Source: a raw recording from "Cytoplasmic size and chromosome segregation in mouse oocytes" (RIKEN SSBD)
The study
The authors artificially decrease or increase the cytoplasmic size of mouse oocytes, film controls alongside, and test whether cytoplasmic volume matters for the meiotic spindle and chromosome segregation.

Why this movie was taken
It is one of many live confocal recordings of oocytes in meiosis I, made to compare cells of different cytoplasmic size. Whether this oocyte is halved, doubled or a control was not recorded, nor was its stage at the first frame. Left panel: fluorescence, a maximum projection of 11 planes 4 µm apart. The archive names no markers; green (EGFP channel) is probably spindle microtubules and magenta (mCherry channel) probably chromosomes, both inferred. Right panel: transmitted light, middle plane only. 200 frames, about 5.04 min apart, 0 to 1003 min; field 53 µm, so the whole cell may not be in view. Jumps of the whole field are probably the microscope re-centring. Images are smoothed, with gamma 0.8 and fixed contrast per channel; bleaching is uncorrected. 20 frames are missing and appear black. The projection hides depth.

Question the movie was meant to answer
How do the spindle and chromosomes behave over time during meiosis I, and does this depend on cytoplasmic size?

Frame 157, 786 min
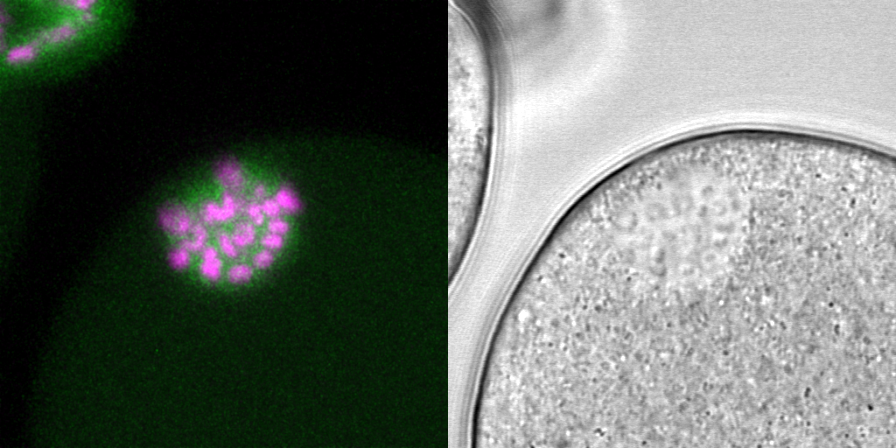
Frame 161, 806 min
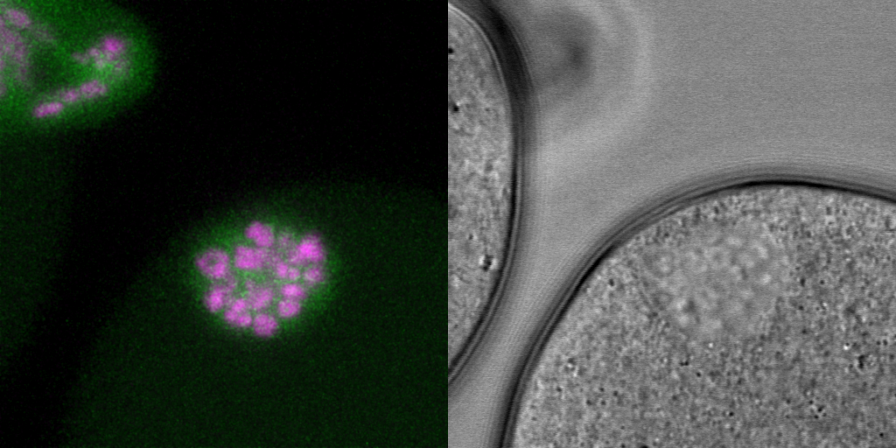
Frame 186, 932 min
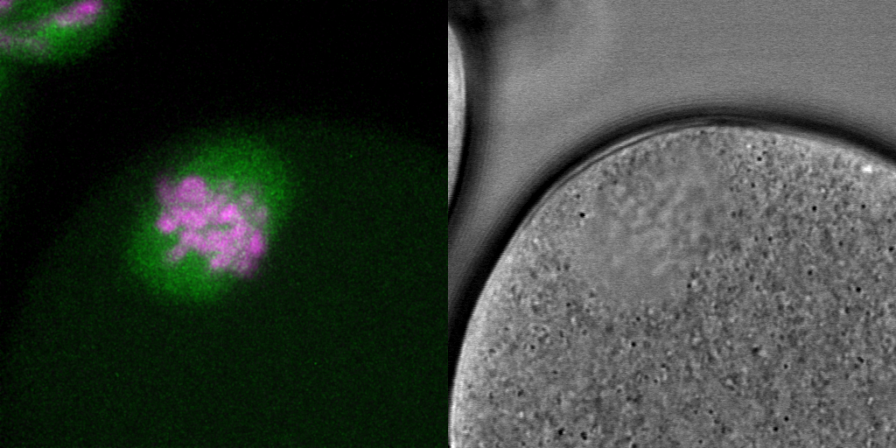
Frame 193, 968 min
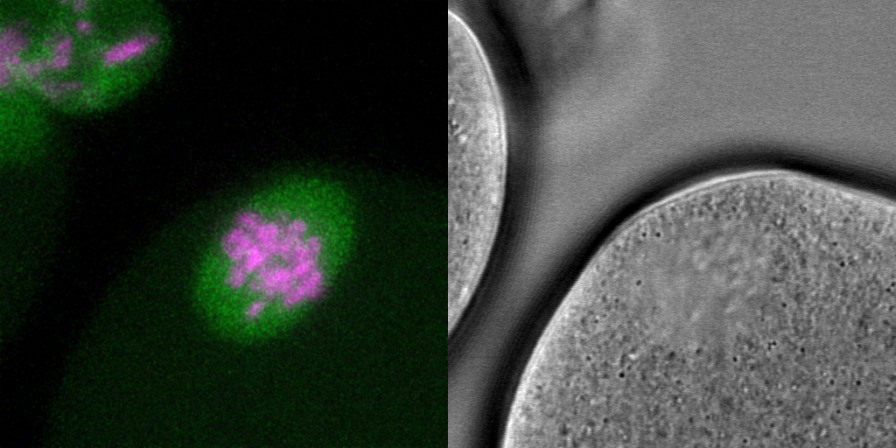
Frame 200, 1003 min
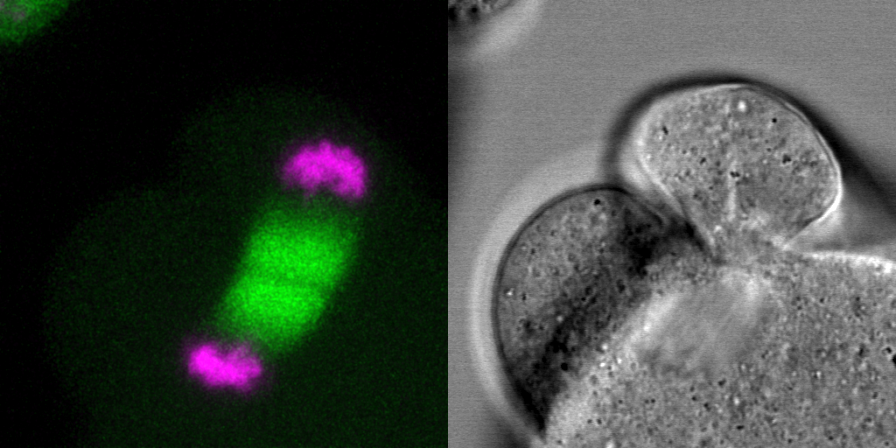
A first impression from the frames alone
A second, polar-body-sized bulge forms beside the chromosome set that should stay in the oocyte. Seen: two large lobes flank the anaphase spindle at 1003 min; one holds the outer set and the other lies beside the inner set. The spindle lies obliquely near the cortex, so neither set is deep in the cell. Inference: chromatin-derived Ran-GTP from both sets may reorganize nearby cortex, or pressure from ring constriction may push out weakened cortex. Known: paired protrusions occur in meiosis II and one can resorb (PMC6168559). The outcome is not filmed.

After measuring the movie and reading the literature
Two bulges beside the meiosis I spindle
In all three filmed first divisions of mouse egg cells, two bulges rather than one pushed out beside the dividing spindle, but the second bulge was never shown to be caused by the chromosomes that stay in the egg.

What could not be tested comes first. The proposed cause, Ran-GTP from the inner chromosome set or pressure from the ring, needs actin, myosin, Rho or Ran imaging and three-dimensional distances. These recordings have neither, so the cause stays open.

The second bulge is real. In the main movie the first bulge rises at frame 194, with anaphase I, and a second lobe is plain from frame 198. The notch between them is 2.18 µm at frame 198, 1.68 at 199 and 3.45 at 200, against 0.48-0.75 µm irregularities before anaphase. Both lobes are continuous with the oocyte and carry its green signal. They appear in the transmitted plane too, so the projection did not create them. By hand tracing the second lobe ends at 436 µm², and the one holding the outer set at 343 µm².

The inner set lies beside the second lobe, 4-8 µm outside it in projection, and 13-18 µm from the outline. It is thus not close to the surface, which weakens a purely chromatin-based reading.

Two bulges appear in 3 of 3 divisions filmed: main, L1 and L6. L4 does not divide while filmed. In L1 two lobes flank a nearly tangential spindle, which then turns; one set ends 27-28 µm deep and the other is extruded. The lobes merge into one broad polar body. In L6 the cortex furrows over the midzone while both sets are about 11 µm deep, and a small chromosome-free bleb forms away from the retained set and persists. A zona is present in L1 and L6, so its absence is not required.

The shapes resemble meiosis II, where two protrusions flank the furrow, the spindle rotates and the inner protrusion collapses (PMC8448345). Collapse was seen in neither of the two completed divisions here, and the main spindle did not turn in the plane, so the resemblance is partial. I favour an oblique, near-surface spindle whose midzone furrows the near cortex, with protrusion on either side; squeezing of cytoplasm by the furrow is a serious rival. PMC6168559 already describes non-perpendicular meiosis I spindles with early near-side furrowing.

A possible extra is that in L1 the set first over the larger lobe was the one retained. This is 1 of 2 completed divisions; in L6 the nearer set was extruded, and L1 lacks the frame in which the lobes arose. It is a lead only.

Treatments are unrecorded, so nothing can be said about cell size. The source abstract does not mention bulges; the full text was not available.

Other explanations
1. Pressure bleb: furrow constriction squeezes cytoplasm through weak cortex (about 35% as main cause; may act together with the above). For: in the main movie the second lobe comes later, grows fast and holds no chromosomes; the L6 bleb is round, chromosome-free and away from the retained set. Against: in L1 the left lobe region takes in the extruded set.
2. Near-equal or failing cleavage from an oblique spindle (about 5%). PMC6168559 reports near-symmetrical cleavage when such spindles form no protrusion; here protrusion is clear. Not excluded in the main movie, which stops at frame 200.
3. Lobe of another cell: rejected; continuous outline, matching green level.
4. Missing zona pellucida: no zona is seen in the main movie, but L1 and L6 have one and still form two bulges, so zona loss is not required.
5. Altered cytoplasmic size: untestable; treatments unrecorded. Fitted radius about 33-36 µm does not suggest a doubled cell (inference).

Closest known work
Nearest: PMC8448345 (opened, passages): meiosis II; two protrusions over the two chromatid sets, furrow between, stochastic symmetry breaking, rotation, collapse of the inner protrusion. Same: paired bulges with a midzone furrow, and rotation in L1. Differs: meiosis II, activated eggs; and no collapse was seen here.
PMC6168559 (opened): meiosis I; non-perpendicular spindles furrow the near cortex early, and become asymmetric when one pole anchors and protrudes. It says two empty protrusions form in meiosis II and that Elbaz 2010 (not opened) described a parallel meiosis I spindle that rotates akin to meiosis II. No paired meiosis I protrusions in the passages read; its movies not seen.
PMC3179692 (opened): meiosis II cap protrusion, unilateral furrow, rotation.
PMC3690527 (opened): active Cdc42 over both meiosis II protrusions; first polar body emission can proceed without functional Cdc42/N-WASP.
PMC7341875 (opened, no match to the words sought).
Left as new: paired bulges in 3 of 3 meiosis I divisions here; possibly the L1 change of extruded set.

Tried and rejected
Outline notches in frames 188-200 used as a baseline: no second bulge claimed before 197-198. Neighbouring-cell lobe and zona loss rejected as above. Circle fits failed in most L1 and L4 frames, so cell size was not compared between movies. Neighbour oocyte in the main movie (frames 110-116) has a multi-part polar body but is out of focus and partly outside the field; not counted. 
Could the display have produced it? The two lobes: unlikely, since they appear in the single transmitted plane as well as in the projected green outline, and frames 193-200 contain no repeats. Set-in-lobe and depth statements: yes, partly, because the projection can place a set over a lobe lying at another depth. L1 angles include turning of the whole oocyte. The excerpt ends at frame 200, so the fate of the main lobe is unknown.
Withdrawn from my first version: that one bulge is absorbed or collapses, and that the L1 switch is more than a single projected case.

